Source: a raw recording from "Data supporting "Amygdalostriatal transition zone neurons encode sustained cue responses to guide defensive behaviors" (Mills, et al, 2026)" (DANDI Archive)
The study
The authors image calcium in Drd1a- or Drd2-expressing neurons of the amygdalostriatal transition zone (ASt), between the amygdala and the tail of the striatum, in freely moving mice. The mice do a reward-tone/shock-tone task or contextual fear conditioning. The study asks how these neurons represent threat and reward cues and how this relates to defensive behaviour.

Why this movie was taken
It is one of many recordings, made to compare ASt activity across cell types, mice and contexts. Here male Drd2-Cre mouse J908 is in the fear-conditioned context on day 4; the same mouse was also filmed in an unconditioned control context. Imaging is one-photon, through a head-mounted Miniscope; the calcium indicator (not named) brightens when a neuron is active. Left: fluorescence, mostly out-of-focus glow. Right: local change from each pixel's baseline (30th percentile of the clip), smoothed, diffuse background subtracted; active cells are bright spots, paired light and dark edges are residual motion. The clip lasts 59.57 s (178 frames, about 0.34 s apart, each averaging 5 raw frames) and starts 240 s into the recording. No stimuli are logged and no behaviour is shown. Motion-corrected by the authors; bleaching not corrected. Scale not recorded; the picture may be rotated or mirrored.

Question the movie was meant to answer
Which Drd2 neurons, if any, change their calcium signal while the mouse is in this context, when, and for how long?

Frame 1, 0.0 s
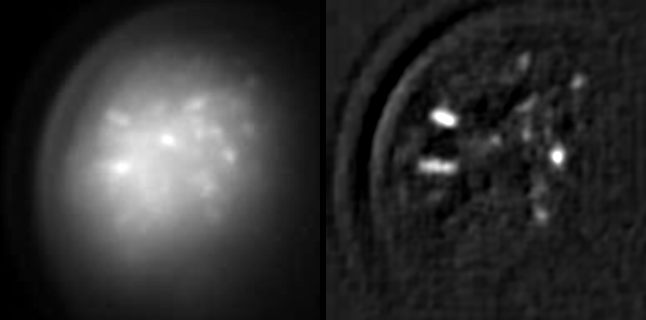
The cells here are Drd2-expressing neurons of the ASt, most of them probably GABAergic, striatal-type spiny projection neurons. In striatum generally, such cells rest hyperpolarized and fire only when convergent excitatory input, here likely from cortex, thalamus and amygdala, depolarizes them together. Dopamine acting on Gi-coupled D2 receptors tends to dampen that excitability. Spikes open voltage-gated calcium channels, and the indicator reports the calcium that enters, outlasting the spikes while pumps and buffers clear it. The recording asks which cells are recruited, and for how long, when a mouse is back in a context paired with shock, with no logged cue to drive them.

At this moment a small subset is already active. Two sites near one flank of the field and a compact cell on the opposite flank stand well above their baselines; one of the paired sites is drawn out and may be two adjacent cells or a soma with its process. Several neighbours are only weakly raised, and most of the field is quiet. The bright cell at the centre of the raw view barely registers as a change, so its brightness is mostly standing fluorescence, from high indicator expression or sustained calcium. Onsets precede the clip, and whether the mouse is freezing is unknown.

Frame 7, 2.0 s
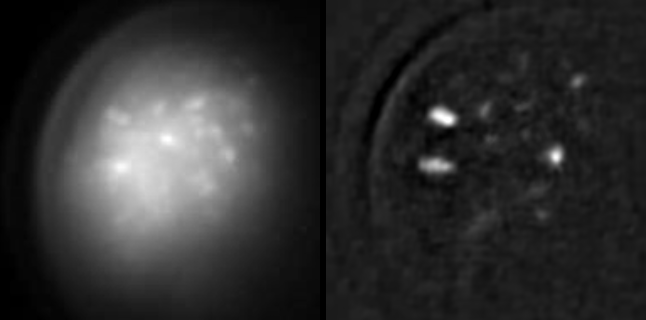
The ensemble is turning over: cells that fired before the clip are clearing calcium while another is recruited. Both paired sites and the compact cell on the opposite flank fall smoothly, each by about a quarter over the 2 s, as expected if firing has slowed or stopped and pumps are clearing calcium faster than new spikes admit it. The upper cell looks steady only because its signal exceeds the top of the display range. The three may therefore have fired at much the same time, although their onsets are not recorded.

Between the upper cell and the middle of the field, a quiet neighbour begins to rise at about 1.3–1.7 s and is clearer by 2.0 s, also in the raw fluorescence. It is probably starting to fire, still weakly, on its own excitatory input, since no other cell rises sharply with it.

Several weakly raised neighbours also fade steadily within about 2 s, even when the small tissue shifts are allowed for, so most were probably clearing calcium from earlier firing. Displacement, seen in the motion band at the field's edge, may have added to the faintest of them.

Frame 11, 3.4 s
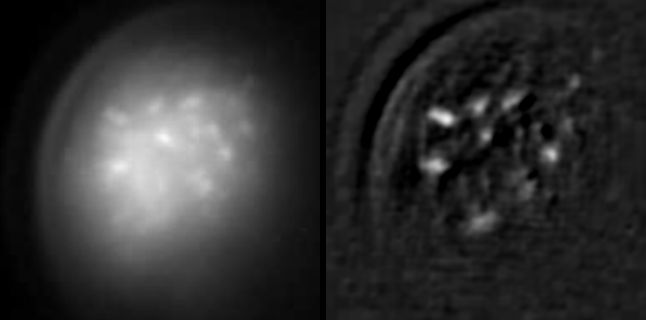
The brain tissue is shifting under the lens, probably because the mouse moved its head, so most of the new signal here is mechanical rather than neural. From about 3.0 s, the bright central cell and several neighbours gain light edges on one side and dark ones on the other, and the raw cells slide slightly in that same direction. The dark patches are therefore not cells being silenced. That movement also hints that the mouse was not fully still, though behaviour is not shown.

The calcium left from earlier firing outlasts the shift. Both paired-site cells and the compact cell on the opposite flank keep falling at their earlier pace, so clearance explains all three without new spikes.

The neighbour recruited earlier is brighter than at 2.0 s, and a diffuse, perhaps deeper source well away from it, beyond the centre, rises by 2.7 s, before the strongest displacement. Neither has a clear dark partner, so real calcium entry is plausible, but the later part of both rises is uncertain.

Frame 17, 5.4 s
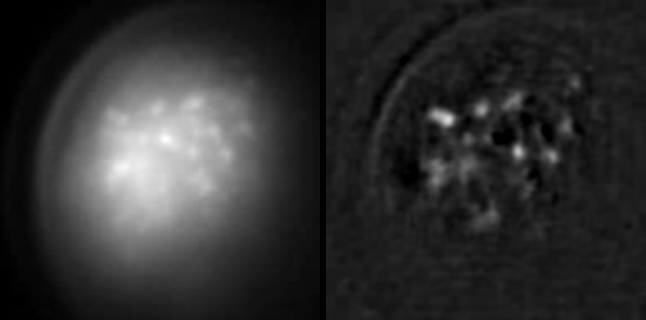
A previously quiet cell beside the bright central neuron fires what is probably a brief burst, the clearest single-cell event so far. Its calcium signal emerges at 3.7 s, climbs steeply to a peak near 4.2 s and is clearly falling by 5.4 s, as expected when a few spikes open calcium channels and clearance then takes over. The shift persists in the dark patches beside the central cell, but it began earlier and does not follow this rise and fall; a matching spot also appears in the raw fluorescence.

Other cells begin to join. A source on the near-flank side of the centre rises at about 4.7 s, and by 5.4 s another brightens nearer the central neuron. A weak glow also starts at the bright raw cell just beside the lower paired site, whose own sharp signal is fading. These steps are staggered by about a second, which argues against one field-wide volley of input, though tissue settling may shape the glow. The upper paired cell declines smoothly, still clearing calcium from firing before the clip. The diffuse source recruited earlier fades gradually.

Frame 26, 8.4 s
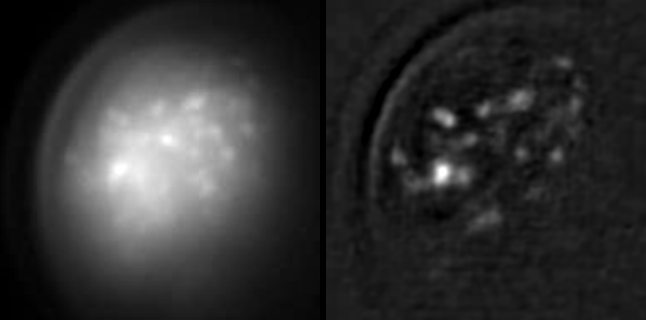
A neuron beside the lower paired site bursts, and several of its neighbours become active with it. It is the second bright cell of the raw view, touching but distinct from the elongated lower site, whose own calcium has nearly cleared. A broad glow draws into a compact peak on this cell by 7.4 s, then climbs steeply through 8.4 s while the raw cell brightens. This points to a burst, with calcium still entering faster than it is cleared. By 8.4 s an adjacent source has brightened again, and sites toward the near flank have appeared, including one at the margin that is also faintly visible in the raw view. Elsewhere in striatum, co-activity is greater among nearby spiny neurons, probably through shared excitatory input [PMC12844889]; the same could hold here, although neuropil or scattered light may contribute. The edge band was already strong before these sites appeared, so movement alone explains them poorly.

Recruitment is local: the upper paired cell keeps clearing calcium, and a diffuse source beyond the central neuron peaks near 7.4 s, then fades. A small source on the near-flank side of the central neuron stays weakly raised from about 5.7 s. The dark patches beside the central neuron vanish as the tissue settles, as expected if they were displacement.

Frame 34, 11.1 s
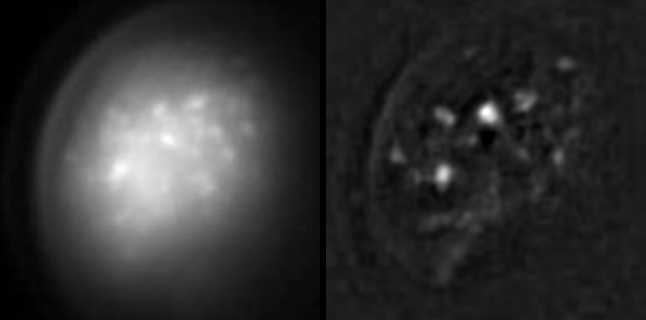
The local burst at the second bright raw cell ends, and activity passes to a different neuron. The burst cell peaks near 8.8 s, then dims slowly over the next 2 s while staying well raised, as expected if firing has slowed and calcium is being cleared. The source adjoining it fades within about a second, so it was probably driven more weakly or lit partly by scattered light. The margin site instead peaks with the burst and holds most of its signal, which favours a separate, co-recruited cell there.

A cell between the upper paired cell and the opposite-flank cell, weakly active until about 10.1 s, brightens steeply by 10.8 s and further by 11.1 s. Its raw spot brightens too, which supports a burst. The dark patch beneath it covers the bright central neuron; with the edge band changing and a diffuse glow appearing below at the same time, tissue shift or background subtraction may explain it better than silencing.

Near the opposite flank, another cell rises by 9.4 s and has lost about half its signal by 10.8 s, probably a brief, weaker event. The upper paired cell continues its slow decline.

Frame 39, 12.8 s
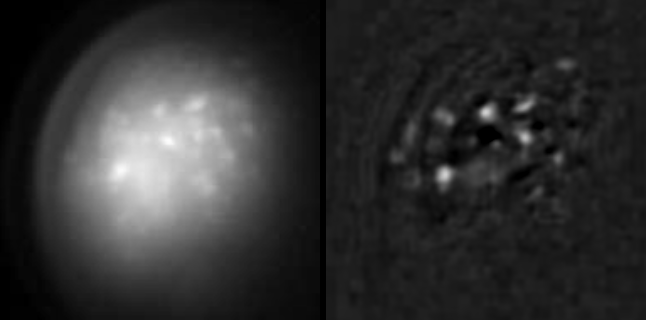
The burst passed on at 11.1 s is now ending, and a new one begins. The cell between the upper paired cell and the opposite flank stays near its peak until about 11.4 s, then dims steadily through 12.8 s, probably because firing has slowed or stopped and calcium is being cleared. The burst cell beside the lower paired site falls more slowly and is still well raised; residual firing or slow clearance could hold it up. The upper paired cell weakens further.

Toward the opposite flank, a compact neuron lights up at 12.5 s and sharpens by 12.8 s. Its raw fluorescence jumps in well under a second even when the tissue shift is allowed for, so it is probably firing a burst despite the dark patches nearby.

Tissue movement builds from about 11.8 s, with new dark patches toward the opposite flank and curved bands near the edge. The dark patch on the central neuron widens while its bursting neighbour fades, and gains a faint light edge on the opposite side. This favours displacement as the main cause over background subtraction. The diffuse central glow beside the burst cell stays ambiguous.

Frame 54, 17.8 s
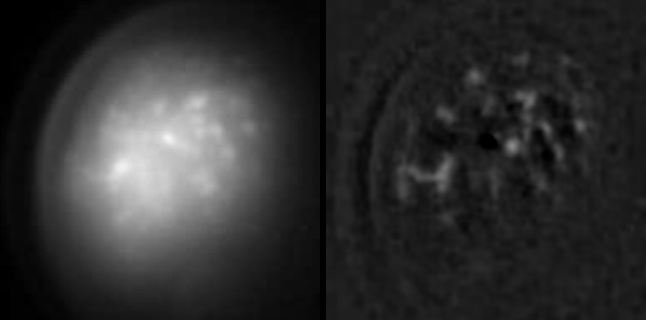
A narrow source on the near-flank side of the slowly fading burst cell becomes active. It appears by 13.5 s, peaks near 13.8 s and has lost about half its signal by 15.5 s, and a matching streak in the raw fluorescence supports real calcium entry. The burst cell's decline pauses as it appears, so this could be that neuron's dendrite, or a separate neighbour spilling light onto it. By 17.8 s renewed tissue movement distorts its outline.

The neuron that lit up toward the opposite flank peaks near 13.5 s and decays over about 3 s, as expected after a brief burst. At 15.1–15.5 s a quiet cell beyond the fading 11.1 s burster lights up sharply, while the diffuse glow beside the burst cell, perhaps a deeper source, is briefly stronger. That glow is gone by 16.8 s, whereas the compact cell fades more slowly.

The central neuron's dark patch persists even when the edge bands weaken. Its fluorescence has fallen gradually since the start of the clip even when shift is allowed for, so calcium left from earlier firing has probably cleared, with displacement deepening the patch. The late spot beside it is ambiguous.

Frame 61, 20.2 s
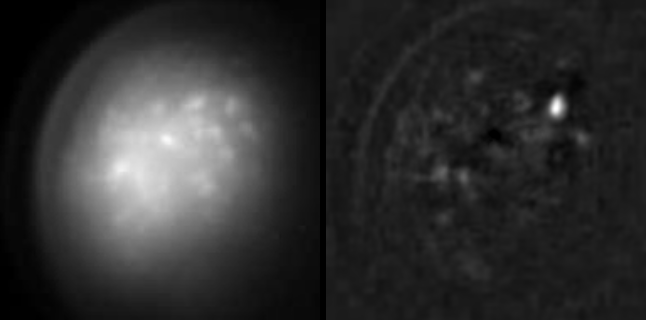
A neuron toward the opposite flank fires what is probably a strong burst while most other activity subsides. Its calcium signal is distinct by 18.8 s, climbs steeply through 19.5 s and nears a plateau by 19.9–20.2 s, so calcium entry is probably now close to balancing clearance. The same cell brightens in the raw fluorescence, and it grows as the surrounding light-dark pairs fade, which makes displacement a poor explanation. No neighbour rises comparably, pointing to drive that reaches this cell selectively, or to its own higher excitability, rather than a shared local volley.

The narrow source beside the lower paired cell keeps fading, as expected if firing has stopped. The late spot beside the central neuron disappears by 18.8 s as the tissue settles, so it was probably displacement. The central neuron's dark patch shrinks more slowly, which leaves both displacement and a real calcium drop possible. Small spots appearing at 20.2 s coincide with a new edge band, so their onset is uncertain.

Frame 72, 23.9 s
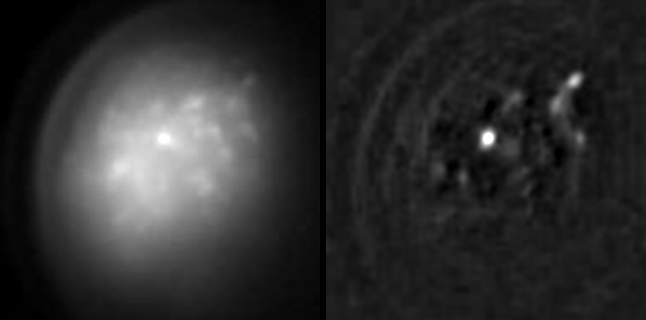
The bright central neuron, until now mostly standing fluorescence, fires what is probably a strong burst. Its dark patch is gone by 20.9 s; calcium then appears at 21.2–21.5 s, climbs steeply by 22.2 s and stays very high through 23.9 s. The raw cell brightens too, and the rise precedes the displacement that builds from 23.2 s, so calcium entry is the better explanation. Its earlier brightness therefore did not mean that its indicator was saturated. Faint lines extend from the soma at 22.2–22.5 s. A small source lying along one of them brightens abruptly at 21.2 s, as the central neuron is only starting to rise, and fades while the soma is still high, so that line is at least partly another cell; the rest may be dendrites filling with calcium.

The 20.2 s burster decays steadily, as expected if its firing has slowed. A neighbour beside it, first visible at 20.2 s, peaks near 21.2 s and slowly weakens, so its onset was probably real. Beyond the burster, another source emerges at 23.2 s and is strong by 23.9 s, also in the raw view, so it is probably newly active; displacement may exaggerate the streak joining them.

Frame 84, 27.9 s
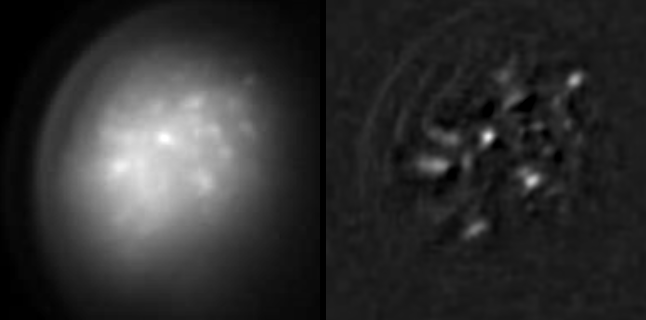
The central neuron's burst is ending while activity appears elsewhere. Its calcium stays high to about 24.9–25.6 s, then falls but remains raised at 27.9 s, as expected if firing has slowed and clearance is gradually catching up. The outer source that emerged at 23.2 s peaks around 24.4 s and decays slowly, supporting real activity, while the 20.2 s burster beside it nears baseline.

A narrow source beside the central neuron, toward the near flank, brightens by 25.6–25.9 s and weakens by 27.3 s. Its rise survives correction for tissue shift, so it is probably a brief neuronal or dendritic event.

On the opposite-flank side of the centre, a neuron rises at about 27 s and peaks by 27.6–27.9 s. Its raw spot brightens too, so this is probably a burst. A source farther from the centre sharpens at the same time, more tentatively. At 27.6–27.9 s two elongated near-flank sources also light up together. They brighten at fixed places in the raw fluorescence even when shift is allowed for, so they are probably newly firing cells, and the lower one lies exactly where the lower paired site was at the start. The dark partner beside it shows that movement adds to the picture.

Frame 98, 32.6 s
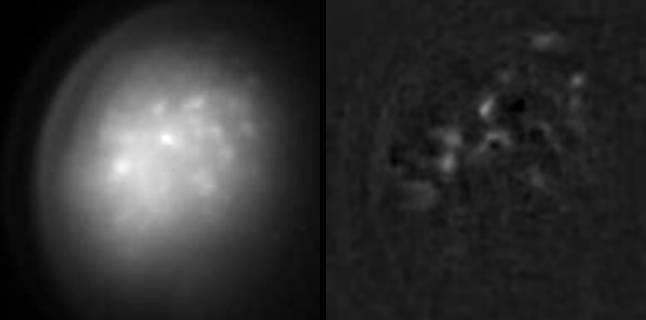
Two near-flank sources are active together, while the brief firing that began on the opposite-flank side of the centre ends. Both sharpen by 28.6 s as most light-dark pairs vanish. The one nearer the central neuron's level holds through 30.3 s, whereas the lower one, the elongated site already active at the start of the clip, loses about half its signal by then. Their joint onset makes shared input plausible. The 27.3 s neuron and its more distant companion have nearly faded by 29.6 s, consistent with short bursts.

The neuron next to the central one that burst at 11.1 s fires again: it rises from 29.6 s, peaks near 31.0 s and remains raised at 32.6 s, with its raw spot brightening too. Near the opposite flank, another cell brightens briefly around 30.0 s. The central neuron keeps clearing calcium. A curved process joins it at 30.3–31.0 s, possibly a dendrite, so the narrow source active at 25.9 s may belong to it. Its final arch around a dark core accompanies a small tissue shift and shows neither new firing nor silencing. A compact near-flank spot that is clear by 32.6 s rises slightly after the shift is allowed for, so it may be weakly active.

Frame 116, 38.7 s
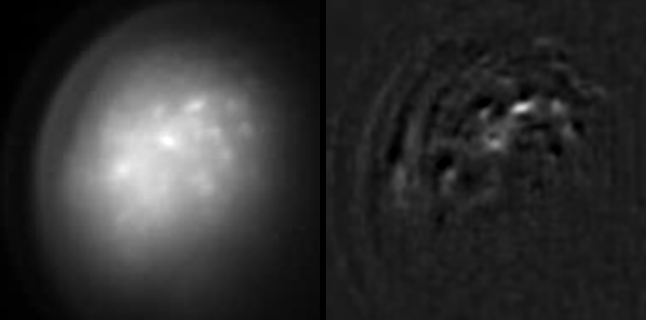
Activity moves to two adjacent neurons on the opposite flank as earlier firing winds down. The lower one rises sharply at 34.3 s and is fading by 35.0 s. Its upper neighbour follows at 35.7 s, peaks around 36.0 s and stays raised at 37.7 s, when most light-dark pairs have gone. That upper neuron is the one that burst at 20.2 s, so it is recruited a second time, more weakly. Both brighten in the raw view, so these are probably short, staggered bursts, perhaps from overlapping but not identical input.

The cell next to the central neuron clears calcium slowly. The compact near-flank spot persists at 33.7 s, then fades as its raw cell dims, so it was probably real activity. The central neuron loses its remaining signal by 36.7 s, as expected once its burst ended.

At 38.7 s a sharp tissue shift reverses the light-dark order around several cells as a broad glow appears around the central neuron, so its source is uncertain. The bright, elongated cell beyond it already had a faint signal at 37.4–37.7 s and was rising at 38.4 s, before the shift, and it also brightens in the raw view. It is probably starting to fire, with displacement exaggerating it.

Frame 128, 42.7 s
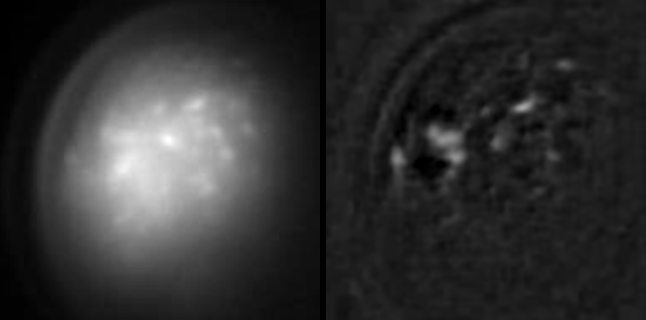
A broad calcium signal rises around the bright central neuron while the elongated cell beyond it keeps firing. The glow builds by 39.0–39.4 s with the raw fluorescence brightening, stays strong past 40.4 s, after the first jolt of movement, and falls to a faint remnant by 42.7 s. It is between two and three times as extensive as the neuron's burst near 22 s and centred about half a cell width away, so it may combine that neuron with a deeper or neighbouring source, or with active neuropil; a second burst of the same cell is possible but not certain. The elongated cell peaks near 39.4 s and declines slowly, outlasting the tissue shift that largely settles by 41.4 s. That supports real firing, perhaps on input shared with the central source.

Across the centre from the elongated cell, a cluster begins to brighten at 41.7–42.1 s and spreads by 42.7 s, when a compact source near the field's edge sharpens too. Its main part lies where the upper of the two near-flank sources was active at 28–32 s, and the edge source where the margin site was at 8.4 s. Raw spots match these sites, so renewed local co-recruitment is likely. However, edge bands return and a dark core forms between the sites, where background subtraction may shape the pattern; the core is not evidence of silencing.

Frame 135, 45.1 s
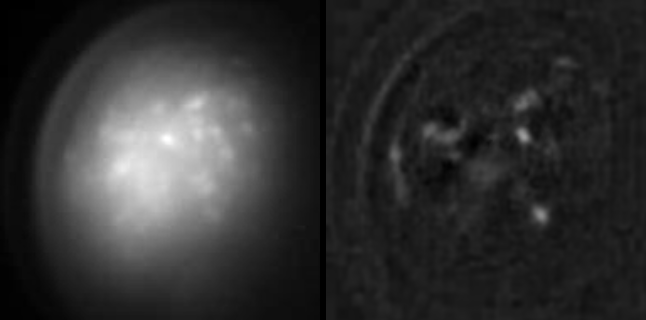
Two well-separated neurons fire in turn as the co-active cluster across the centre winds down. On the far side of the field from the cluster, a cell hinted at by 43.8 s is bright by 44.4 s, holds to 44.8 s and eases slightly by 45.1 s. A raw spot appears there and the edge bands are weak at its onset, so this is probably a brief burst; the same cell was weakly raised and fading at the start of the clip. At 45.1 s the compact neuron that burst at 13.5 s lights up again, abruptly and at the same place, between the central and elongated neurons. Its raw spot brightens just as strongly as before, so renewed firing explains it better than the edge band that returns with it.

The cluster fades gradually but persists after the edge bands nearly vanish at 43.8–44.4 s, which strengthens the case for real co-recruitment. Its dark core weakens with it, so background subtraction probably contributed. The elongated cell and the source near the field's edge also decline, consistent with calcium clearance. The late diffuse central glow may be deeper cells, neuropil or movement.

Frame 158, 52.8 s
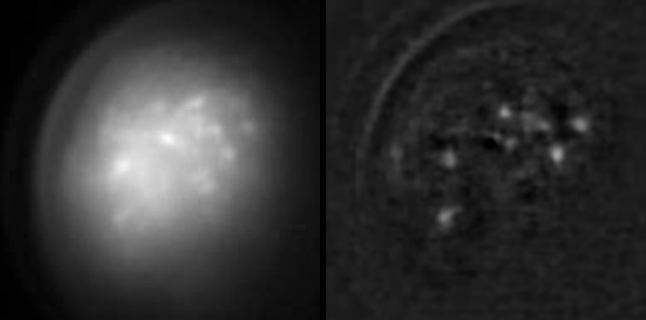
A source at the bright central neuron becomes active again, then the ensemble falls almost silent before several cells become active together. Its calcium rises abruptly at 46.4 s, peaks near 46.8 s and decays through 49.1 s to baseline by 51.5 s. The signal persists after the edge bands weaken, which supports real activity followed by clearance, but it is broader than the neuron's burst near 22 s, so deeper cells or neuropil may contribute. The compact cell beside it peaks near 45.8 s and is mostly cleared by 49.1 s. The far cell and the earlier cluster also decay.

Around 50–51.5 s little remains raised, suggesting that excitatory drive is too weak or scattered to recruit many cells. A source near the lower border, raised since about 46.5 s, fades and then re-brightens by 52.8 s. A spot next to the second bright raw cell fires from about 51.5 s, and several neurons beyond the centre light up, among them the opposite-flank cell that was active at the start of the clip. Raw brightening supports several of these, so shared input is plausible. However, the edge band returns, and the dark core at the central neuron, whose raw image shifts, is probably displacement rather than silencing.

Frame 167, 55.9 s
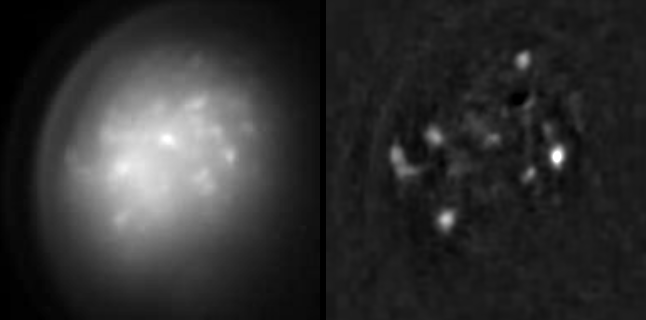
Four widely separated neurons rise while most of the group that lit up at 52.8 s drops out. The opposite-flank cell that was strongly raised at the start of the clip climbs to a peak by 53.8–54.5 s, its raw spot brightening too. It is still near the top of the display range at 55.9 s, but underneath it has lost about a tenth of its signal, so slow clearance after a strong burst, with little further firing, could explain the plateau. A cell at the margin, the site active at 8.4 and 42.7 s, rises just as steeply by 53.8 s but dims by 55.2 s, and the lower-border source peaks near 54.5–54.9 s. A fourth, near the upper border, appears by 53.8 s, eases, and jumps again at 55.9 s, which points to two closely spaced bursts. Their overlapping onsets could reflect distributed shared input, but coincidence is possible.

One member of the earlier near-flank cluster emerges by 55.2 s and brightens by 55.9 s without its former partner, so the two are probably separate cells.

The central dark core vanishes along with the edge band at 55.9 s, supporting displacement. The new dark patch below the upper-border cell and the margin cell's L-shaped extension appear with that same shift, so neither establishes silencing or a dendrite filling with calcium.

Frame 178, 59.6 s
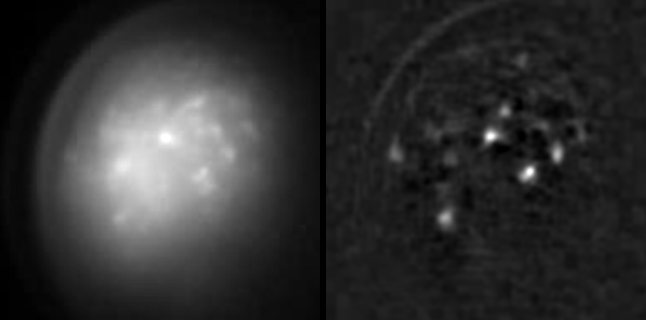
The central neuron fires again, together with a cell between it and the long-active neuron beyond. Both are raised at 55.9 s, climb steeply by 56.5 s and are near peak at 57.2–57.9 s. By 59.6 s the second cell has lost about a quarter of its signal, while the central one is still high. Both brighten in the raw view, and this signal is as compact and as well centred on the central neuron as its burst near 22 s. These are probably bursts with shared drive, though coincidence is possible. The long-active neuron, upper-border, margin and lower-border cells dim gradually, as expected when firing slows and calcium is cleared. The near-flank cell that emerged by 55.2 s also fades.

The glow beside the central neuron peaks near 56.9 s where the 11.1 s burster lies, so it probably includes a third, brief event there. A compact source nearby, already active at 52.5 s, fires again by 58.2–58.6 s. The dark patch below the upper-border cell disappears with its light partner, supporting displacement.

Across the minute, Drd2 neurons are recruited sparsely for seconds, and many of them repeatedly. Without behaviour, this cannot be attributed to threat.

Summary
Drd2-expressing ASt neurons, probably mostly spiny projection neurons, are expected to stay quiet until convergent excitation makes them fire. Calcium then enters and clears over seconds, so the signal outlasts the spikes. Here, small and changing subsets were active, and many cells were recruited more than once. At 0.0 s two near-flank cells and one opposite-flank cell were already raised and only clearing calcium. A separate bright cell beside the lower near-flank one burst with neighbours around 8.4–8.8 s, then activity passed to other cells near 11, 13.5 and 20 s. The central neuron began its first strong burst at 21.2–21.5 s and cleared calcium until about 36.7 s. Broader activity around it returned near 39 s and 46.8 s, and a second compact burst began near 56 s. Near-flank cells rose together at 28 s and 42 s. The ensemble fell almost silent at 50–51.5 s, after which widely separated cells became active, several still raised at 59.6 s. Tissue displacement repeatedly mimicked activation and silencing.

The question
The movie answers this partly. Several Drd2 neurons clearly change. The burst cell beside the lower near-flank site peaks at 8.8 s and takes well over 10 s to clear. The central neuron is high at 21.5–25 s, decays over about another 10 s, and bursts again near 57 s; the intervening 39 and 46.8 s signals are wider, and the first is off-centre, so the same cell is less certain. The opposite-flank cell active at 0 s fires again at 53 s. Others firing at least twice are the 11.1 s burster (again near 31 s), the 13.5 s cell (again near 45 s) and the 20.2 s burster (again near 36 s). Most events fade over roughly 2–8 s. The frames at 8.4, 23.9 and 59.6 s show the clearest cells, supported by raw brightening. Onsets before the clip, signals still raised at its end, display ceilings and displacement limit the timing. Nothing shown links activity to the context, threat or freezing: a minute from the same mouse in the control context, with the same cells in view, shows a similar number of active sites (31 in each by one amplitude criterion) and no fewer events.

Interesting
1. Repeated recruitment is common. By one amplitude criterion about a third of active sites had more than one event in the minute, usually many seconds apart. The central neuron stands out mainly for its high resting fluorescence. That may be strong indicator expression, or it may be a cholinergic interneuron, since these can also express D2 receptors [PMC13201114]. Repetition: confident; identity: speculative. Test with longer recordings, then register imaged cells to ChAT and Drd2 histology.

2. Two adjoining near-flank sources rise together at 28 s and again at 42 s, yet one fires without the other at 55 s. A margin site is active at 8.4, 42.4 and 53.8 s, each time with different partners. This suggests overlapping, flexible local groups sharing some input rather than one fixed assembly. Moderate for recurrence of the same sites, low for the mechanism, given scattered light and edge motion. Test by source extraction with neuropil correction, shuffled correlations and two-photon imaging.

3. Near-silence at 50–51.5 s gives way to distributed activity. This may reflect a change in arousal, movement or neuromodulation. Low confidence, from one episode. Test against synchronized video, accelerometry and dopamine-sensor recordings across many such transitions, in both contexts.

